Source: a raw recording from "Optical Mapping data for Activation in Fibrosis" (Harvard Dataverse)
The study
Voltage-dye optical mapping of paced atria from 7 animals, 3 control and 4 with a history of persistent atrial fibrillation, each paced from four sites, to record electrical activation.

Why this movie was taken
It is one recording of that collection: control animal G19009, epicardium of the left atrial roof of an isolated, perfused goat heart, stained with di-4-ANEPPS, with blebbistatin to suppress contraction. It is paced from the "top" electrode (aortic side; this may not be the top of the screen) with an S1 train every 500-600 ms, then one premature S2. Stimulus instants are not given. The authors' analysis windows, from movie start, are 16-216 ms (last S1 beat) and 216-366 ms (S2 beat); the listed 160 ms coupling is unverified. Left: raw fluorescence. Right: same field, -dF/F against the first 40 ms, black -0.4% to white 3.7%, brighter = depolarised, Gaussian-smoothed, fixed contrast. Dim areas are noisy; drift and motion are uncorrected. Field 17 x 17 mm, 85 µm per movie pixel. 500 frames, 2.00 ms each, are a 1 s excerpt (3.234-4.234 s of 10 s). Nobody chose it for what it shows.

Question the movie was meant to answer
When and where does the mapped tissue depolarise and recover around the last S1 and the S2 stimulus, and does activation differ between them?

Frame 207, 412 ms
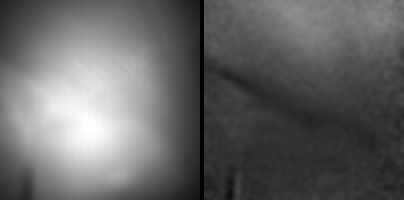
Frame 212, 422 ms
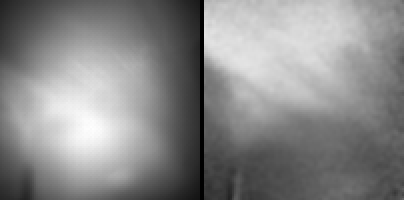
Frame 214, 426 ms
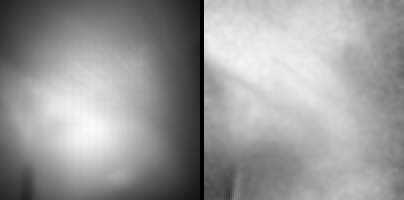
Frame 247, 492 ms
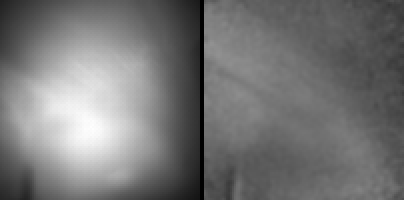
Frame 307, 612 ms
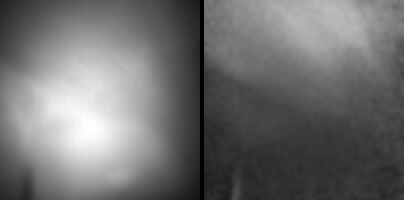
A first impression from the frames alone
Two unrequested beats follow S2 in a control atrium and enter by a route that S1 and S2 reached late. Frames: new depolarisations appear at about 404 and 598 ms, after the S2 analysis window. Both lead from a corner and margin different from the S1/S2 entry. Strip-to-strip intervals are about 174 ms (S1-S2), 150 ms (S2-third) and 197 ms (third-fourth), followed by silence to the end. Knowledge: a premature beat can trigger brief re-entry or focal firing even without chronic AF. Inference: a shared outside source or circuit that lengthens its cycle and stops would fit. The fourth beat falls about 520 ms after S1, inside the pacing range, so a continuing stimulus clock is not fully excluded, although its entry matches the third beat rather than S1. No circuit is visible, so the cause is open.

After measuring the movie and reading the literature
Two extra atrial beats follow one premature stimulus
In one recording from one healthy goat heart, a regular beat and an early beat were followed by two further beats that swept the mapped left-atrial roof from a different edge and then stopped; a brief self-limited arrhythmia from outside the camera's view is the likeliest cause, but cause and mechanism could not be tested.

Untested first: this recording holds one S2, no stimulus marker and no view of the rest of the atria. Whether S2 caused the extra beats, and by what mechanism, cannot be tested here.

What is seen is firm. After the last regular beat and the premature beat, the left-atrial roof of this control heart fired twice more, then was silent to the end. All 100 of 100 tiles show exactly four upstrokes, with intervals of 173, 148 and 195 ms. Beats 1 and 2 spread from the upper left; beats 3 and 4 from the upper margin, earliest at the upper right. In the raw panel these families hold at three upstroke levels: within-pair correlations 0.94-0.99, across 0.03-0.47.

Projection and processing: the raw panel and absence of repeated frames rule out display scaling, smoothing or splicing as the source. Epicardial projection can blur 1-2 ms details and hides deeper paths. Excerpting matters more: 1 s of 10 s cannot show whether such beats occurred before S2.

Several measurements go against a neat single re-entrant route. The upper-centre lags the corner by 4.1 ms in beat 3 and 6.1 ms in beat 4; the corner's lead in beat 3 is imprecise at two of three levels; arrival from below vanishes at 20%. Late arrival of S1 and S2 is not specific to the entry site. Between S2 and beat 3 nothing was detected, but injected events of 10% size or less would also be missed. Similar entry means a shared inlet, perhaps an interatrial pathway, not a proven shared source.

The best inference (about 70%) is a non-sustained run provoked by S2, mainly outside the field. The corner refired 131 ms after S2 reached it, beyond its APD80 of 105 ms. Crossing takes 14 ms in both extra beats despite a 47 ms interval difference, so the variable delay lies outside. Re-entry and a triggered focus are nearly level. Beat 4, 516 ms after S1, could separately be a sinus beat or stimulus, though not from the S1 site by its map.

Of five other movies, four show activity after S2 and control G19011 does not; two of those four change entry at some point, and none shows this exact pattern.

The nearest paper opened is the matching source, PMC8496790 (match inferred): S2 sometimes started AF, and one unrequested beat came from the top in another animal. Control sheep hearts also develop AF after a single S2. Only the description of this run is new; the phenomenon is ordinary.

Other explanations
Triggered focus, about 32% (inside the 70%): fits irregular intervals and a fixed inlet; no site in view. 
Sinus or AV nodal echo for beat 3, about 10% (part of the reciprocation share): known after single premature beats in rabbit and dog; neither node is mapped. 
Chance ectopy unrelated to S2, about 10%: one S2 and a 1 s excerpt of 10 s cannot exclude it. 
Beat 4 as a separate sinus beat or continuing S1 stimulus, about 12%: 516 ms after S1 lies in the 500-600 ms pacing range. Against the same electrode: r=0.13 with S1. Against sinus: beat 3 should reset the node, though interpolation is possible. Does not explain beat 3, so it can coexist with the main reading. 
Extra stimuli or another wire, about 5%: the paper describes one wire set and one S2; untestable. 
Artefact, under 1%: see full report.

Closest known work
Nearest: PMC8496790 (opened): same protocol and probably same data; says S2 can start AF and reports one unrequested beat from the top. Left as new: only the description of this 2-beat run in 1 control and its entry map. 
PMC8424033 (passages opened): explanted control sheep hearts, eight S1 at 500 ms plus one S2; AF inducibility index 0.38 at high left-atrial pressure. Same: single S2, no chronic AF. Differs: electrograms, pulmonary-vein pacing, raised pressure, runs of at least 20 beats. 
PMC1502043 (passages opened): review of sinoatrial echoes after single premature stimuli in rabbit and dog. Same: early re-excitation of normal atria. Differs: sinus node, not mapped here. 
PMC4729779 (Angel 2015, reference 16 of the source paper): attempted, not open; title only.

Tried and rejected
Rejected: display artefact (raw panel agrees at three thresholds); repeated frames (none); beat 4 as S1 from the same electrode (r=0.13); incomplete recovery as the cause of slow crossing in beats 3 and 4 (5-95% spans 13.9 and 13.7 ms despite 148 and 195 ms intervals). 
Tested and left open: in-field bridging between S2 and beat 3 (events of 10% size or less undetectable; my earlier undetrended version, a check, was biased by repolarisation and is withdrawn); arrival from below (fails at 20% level); second inlet (1 of 2 beats). My smoothed maps show no pixel below 0.2 m/s, but smoothing hides thin slow zones. 
Could not run: stimulus markers, repeated S2, earlier train, right-atrial mapping.

